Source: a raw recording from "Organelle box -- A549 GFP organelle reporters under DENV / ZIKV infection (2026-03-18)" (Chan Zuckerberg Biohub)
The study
Live A549 human lung adenocarcinoma cells, each well carrying one of six GFP-tagged organelle markers, were imaged in 3D every 6 hours on a spinning-disk confocal. Wells were Dengue-infected, Zika-infected or uninfected (two replicate wells). The collection lets each marker be compared across these conditions over time.

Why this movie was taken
It is one field of an uninfected control well (B5), one of 16 control fields for this marker, beside 9 Dengue and 8 Zika fields. Left: GFP-tagged ATP1B3, a plasma membrane marker, as a maximum projection that may not span the cells' whole depth; gamma 0.7, and the brightest parts can saturate. Right: label-free phase, one plane, reconstructed from brightfield. There is no separate nuclear or infection channel. Four frames, at 0, 6, 12 and 18 h after the first frame; 0.353 µm per pixel. Filming began a few hours after virus was added to the infected wells. Cells can move, divide or detach unseen between frames. Bleaching, drift and focus were not corrected. Fields of one well may overlap and are not independent replicates. The field was not chosen for what it shows and may be uneventful.

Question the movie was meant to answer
Without virus, how do the distribution and brightness of the ATP1B3 reporter, and the number, shape and arrangement of the cells, compare across 18 h, and do they change at all?

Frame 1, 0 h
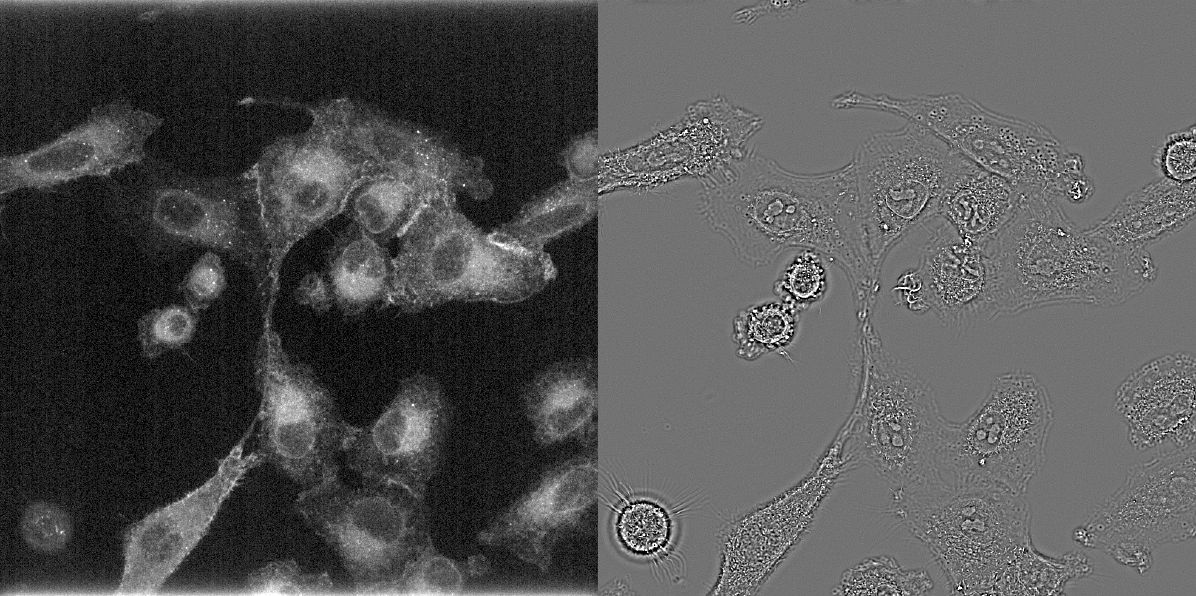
These are A549 lung epithelial tumour cells carrying GFP-tagged ATP1B3, the β3 subunit of the Na⁺/K⁺-ATPase. From other work, the β subunit pairs with a catalytic α subunit in the ER, and the complex passes through the Golgi to the plasma membrane, where it pumps three Na⁺ out and two K⁺ in per ATP. Flaviviruses remodel the ER, so infection could plausibly disturb this traffic; this uninfected field shows how far the reporter and cells drift without virus.

The cells are sparse and spread, with ample free substrate for migration and division. Several form a loose cluster, and slender processes link it to cells below. ATP1B3 is brightest along some cell–cell contacts, where two apposed membranes seen edge-on add their signal. It also outlines nuclei and fills a haze to one side of many of them, probably ER and Golgi pools plus overlying membrane collapsed by the projection. Scattered puncta are probably endosomes or carriers.

Most cells look healthy, flat with clear nucleoli in phase. A few are round: one isolated sphere keeps radiating retraction fibres, consistent with mitotic rounding, while two ragged neighbours could be recent daughters, poorly attached or dying. One frame cannot decide.

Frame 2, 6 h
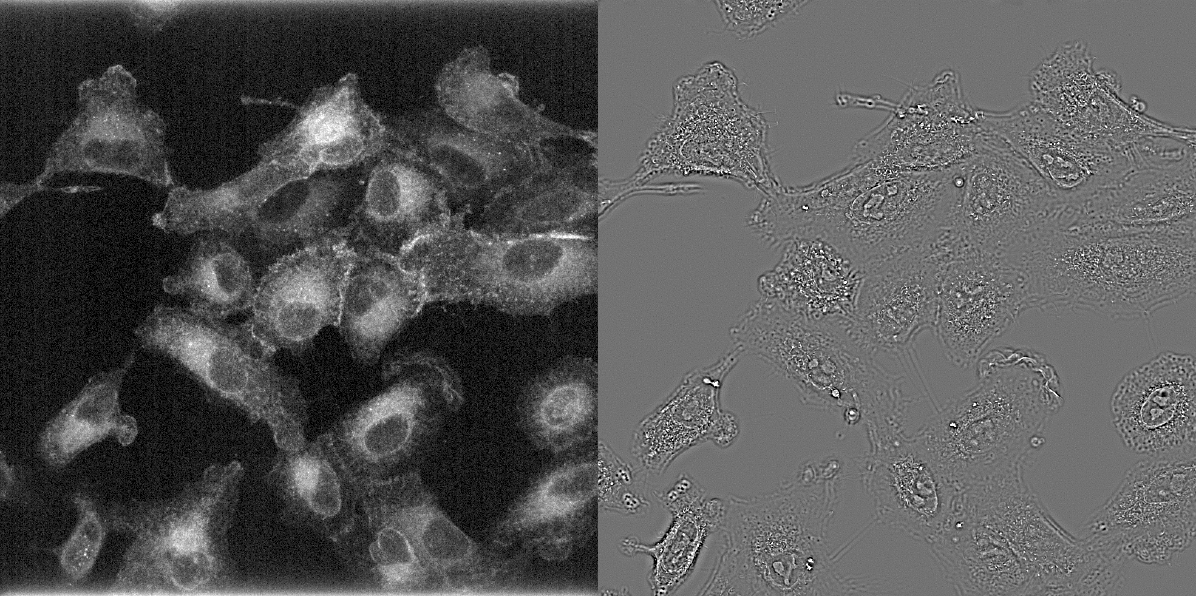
The uninfected cells have moved, spread and remade their contacts. The stretched process that linked the two groups of cells is gone, and cells now occupy much of the gap, so the reporter-bearing cells cover clearly more substrate, rising from roughly two-fifths to a little over half of the field. One cell has a curved, ruffled sheet, probably a lamellipodium reaching onto free substrate. The rearrangement is too great to trace most cells across six hours.

No smooth mitotic-looking sphere remains. Small cells lie near its former site and could be its daughters, though division was not seen. Flattened cells also occupy the area of the two ragged round ones, which weakly favours respreading over death. The field holds somewhat more cells, about 23 against 20 including those cut by the edge, but entry from outside could explain that as well as division.

ATP1B3 keeps its overall pattern: nuclear outline, haze beside the nucleus and cell surface, with no change in average brightness over the cells. Its brightest contacts have shifted, with jagged new borders between central neighbours, probably interdigitating or overlapping membranes. Contact geometry is only part of the story, because one of the brightest cells in the field lies directly against one of the dimmest, with about two and a half times the signal around its nucleus. Neighbours therefore probably carry different amounts of reporter, as well as differing in thickness.

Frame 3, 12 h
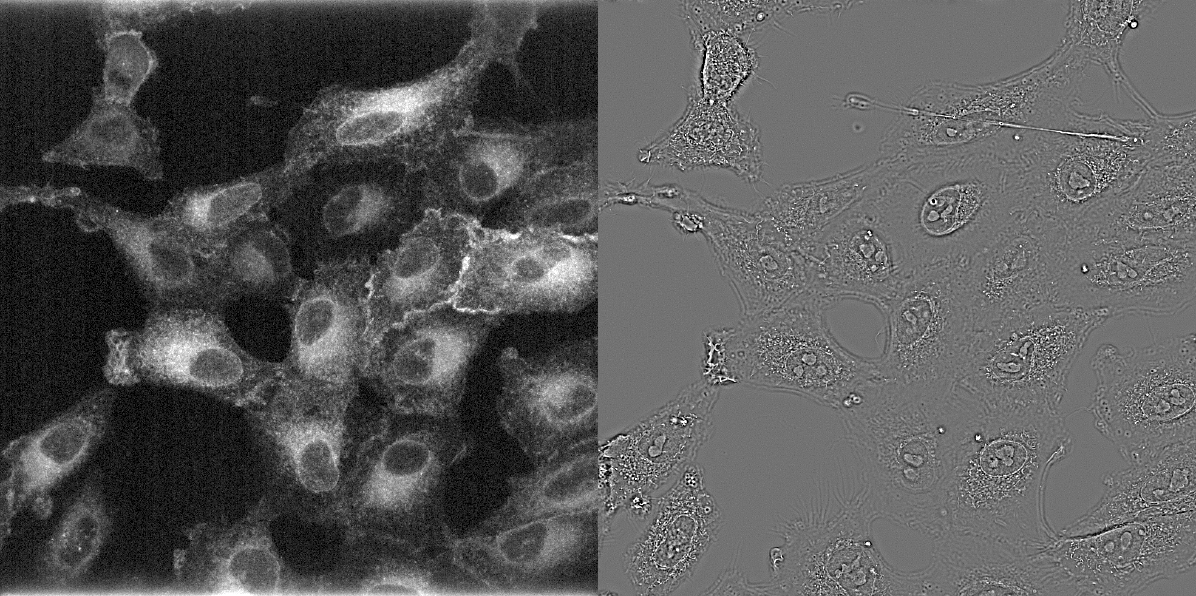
One cell on the free margin has probably divided since 6 h. Where a single spread, triangular cell lay, two smaller cells now meet at a narrow waist, one compact with short spikes and the other already spreading. Neither shows clear nucleoli in phase, as in cells fresh from mitosis. Together they cover about the same area as the earlier cell (roughly 1,250 against 1,300 µm²) and carry nearly the same total ATP1B3, as if one membrane and its reporter had been shared out. A neighbour crawling in from the field edge is the alternative. Cell number rises again, to about 26, but cells crossing the edge confound the count.

The others have joined into a broader network, with neighbours now bordering a rounded gap of bare substrate. The gap's smooth, concave edges suggest cell margins under tension, probably from actomyosin arcs strung between adhesions, though actin is not labelled. The ruffled sheet seen at 6 h has gone, but the bright cell beside the gap now raises a folded, ATP1B3-rich ruffle at its opposite end, so protrusions come and go while the cells stay motile.

ATP1B3 marks longer jagged borders around a few cells on one side of the cluster, so overlapping or interdigitating membranes remain or have re-formed there. The strongest border surrounds the brightest cell in the field, so reporter level probably adds to contact shape. By contrast, one broad, flat cell carries about a third of that cell's perinuclear signal. Nuclear outlines and juxtanuclear haze persist, and the average brightness over the cells is unchanged.

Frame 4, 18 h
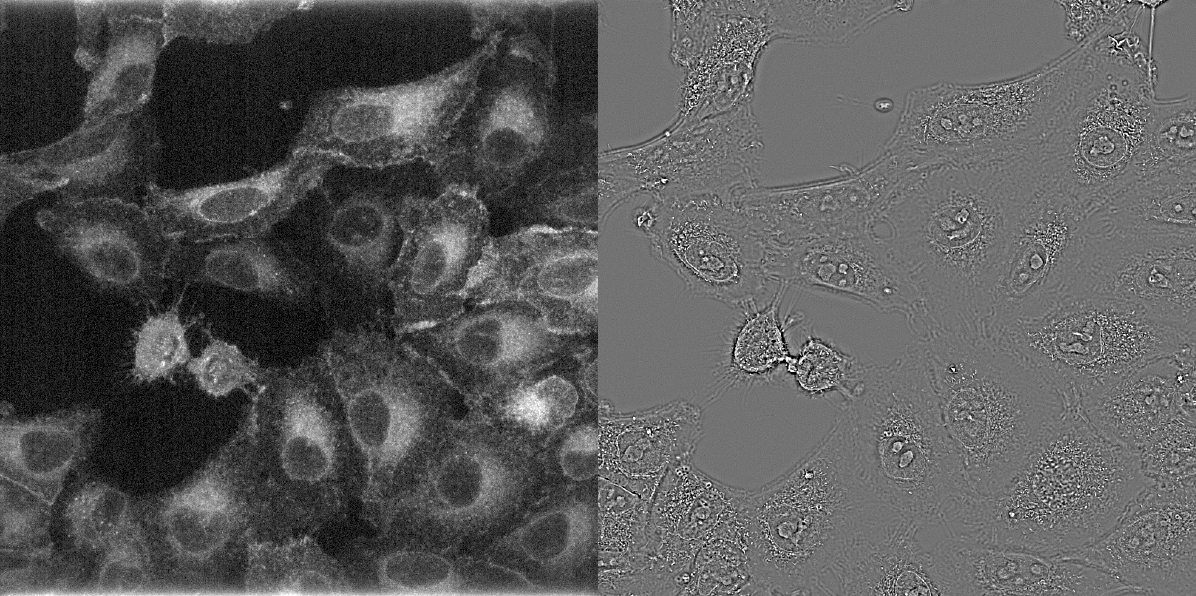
One cell beside the bare gap has probably divided. Two small, compact cells, joined by a narrow bridge and bearing short spikes, now straddle the spot where a spread, bright cell bordered the gap at 12 h. They are most likely daughters late in cytokinesis, held by an intercellular bridge and retraction fibres; two shrinking or detaching cells would be the alternative. Rounding by their parent would also explain why the gap now opens into the neighbouring free substrate. The pair looks evenly bright, but its average ATP1B3 signal is no higher than the presumed parent's, so the cells probably inherited a high level rather than gaining one. The one-sided juxtanuclear haze of that parent is not evident in them, as expected if the Golgi has been dispersed for mitosis and the cells are rounded. The two cells that met at a narrow waist at 12 h have meanwhile flattened, and nucleoli are visible in them, which supports division over death there.

On the other side, the long jagged borders have largely given way to a broad patch and short, straight segments, while a new wavy ATP1B3-rich border lines the edge of a bright cell against the broad dim one. Contacts therefore keep remodelling. One compact cell has intense juxtanuclear ATP1B3, while the broad dim cell seems to persist, supporting differences between cells.

Across 18 h the field becomes clearly more crowded: about 20 cells become about 30, counting those cut by the edge, and reporter-bearing cells go from about two-fifths of the area to over two-thirds. ATP1B3 retains its nuclear outline, juxtanuclear haze and surface signal. Its average brightness over the cells is steady to 12 h and at most about a tenth lower now, which cell spreading or bleaching could produce.

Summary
These uninfected A549 cells carry tagged ATP1B3, the β3 subunit of the Na⁺/K⁺-ATPase. From other work, Na⁺/K⁺-ATPase β subunits assemble with an α subunit in the ER, and only the assembled pair travels through the Golgi to the plasma membrane (PMC8192048). The signal here fits that route: nuclear outlines and juxtanuclear haze, probably ER and Golgi plus overlying membrane, together with cell edges and contacts.

At 0 h the cells formed sparse clusters linked by slender processes, with a few round cells nearby. By 6 h they had migrated and respread, and the process between the groups was gone. By 12 h they had joined into a broad network around bare gaps, with jagged ATP1B3-rich borders on one side, and one cell on the free margin had probably become two. By 18 h they covered much more substrate, those borders had been remodelled, and two small cells joined by a narrow bridge were probably late-cytokinesis daughters. Migration and contact turnover are clear, whereas division is inferred from still frames.

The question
Yes for the cells, and little for the reporter. About 20 cells become about 30, counting those cut by the edge, and reporter-bearing cells go from roughly 43% to 72% of the area. Two probable divisions contribute, and so may entry across the edges. Most cells remain flat with clear nucleoli. The reporter's basic distribution persists in all four frames; the position and form of its brightest contacts change throughout. Its average brightness over the cells is steady to 12 h and at most about a tenth lower at 18 h. That fall depends on where the cell edge is drawn, so I do not read it as loss of ATP1B3. Three other control fields also fill in, with average brightness ending about 4–13% below its start. Bleaching, focus, gamma and saturation could hide or mimic changes of that size. Viral comparisons should therefore allow for crowding, and for the two- to fourfold differences in perinuclear signal among cells of one frame. These few fields cannot set the full control range or show a viral effect.

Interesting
1. A broad, flat cell carries little ATP1B3 at 12 h and probably persists at 18 h, when it has the weakest perinuclear signal of the cells measured. This could reflect silencing, mixed clones or dilution over a large surface. I am fairly sure it is dim, but unsure why. Sorting dim and bright cells, regrowing them and staining total ATP1B3 would separate these.

2. Only some contacts have jagged, bright ATP1B3 borders (clearest at 6 and 12 h), and at 12 h the strongest surrounds the brightest cell. They could be interdigitating membranes, overlap, local pump enrichment or simply more reporter in that cell. The pattern is clear, but the cause is not. 3D stacks with a neutral membrane dye and E-cadherin would show whether ATP1B3 exceeds membrane amount.

3. At 0 h a cell's process ends on free substrate. Its tip stays almost in place at 6 and 12 h, when it is the free end of a thin strand, about 110 µm long at 12 h, that runs across neighbouring cells. By 18 h the strand is gone, and a body about 5 µm across lies some 10–15 µm from the old tip, with a faint trail back to it. A migrating cell may have drawn out a long retraction fibre that then broke. My confidence is moderate for the fibre and low for a migrasome, since migrasomes are usually 0.5–3 µm (PMC7617726). Minute-scale imaging with tetraspanin-4 could test it.

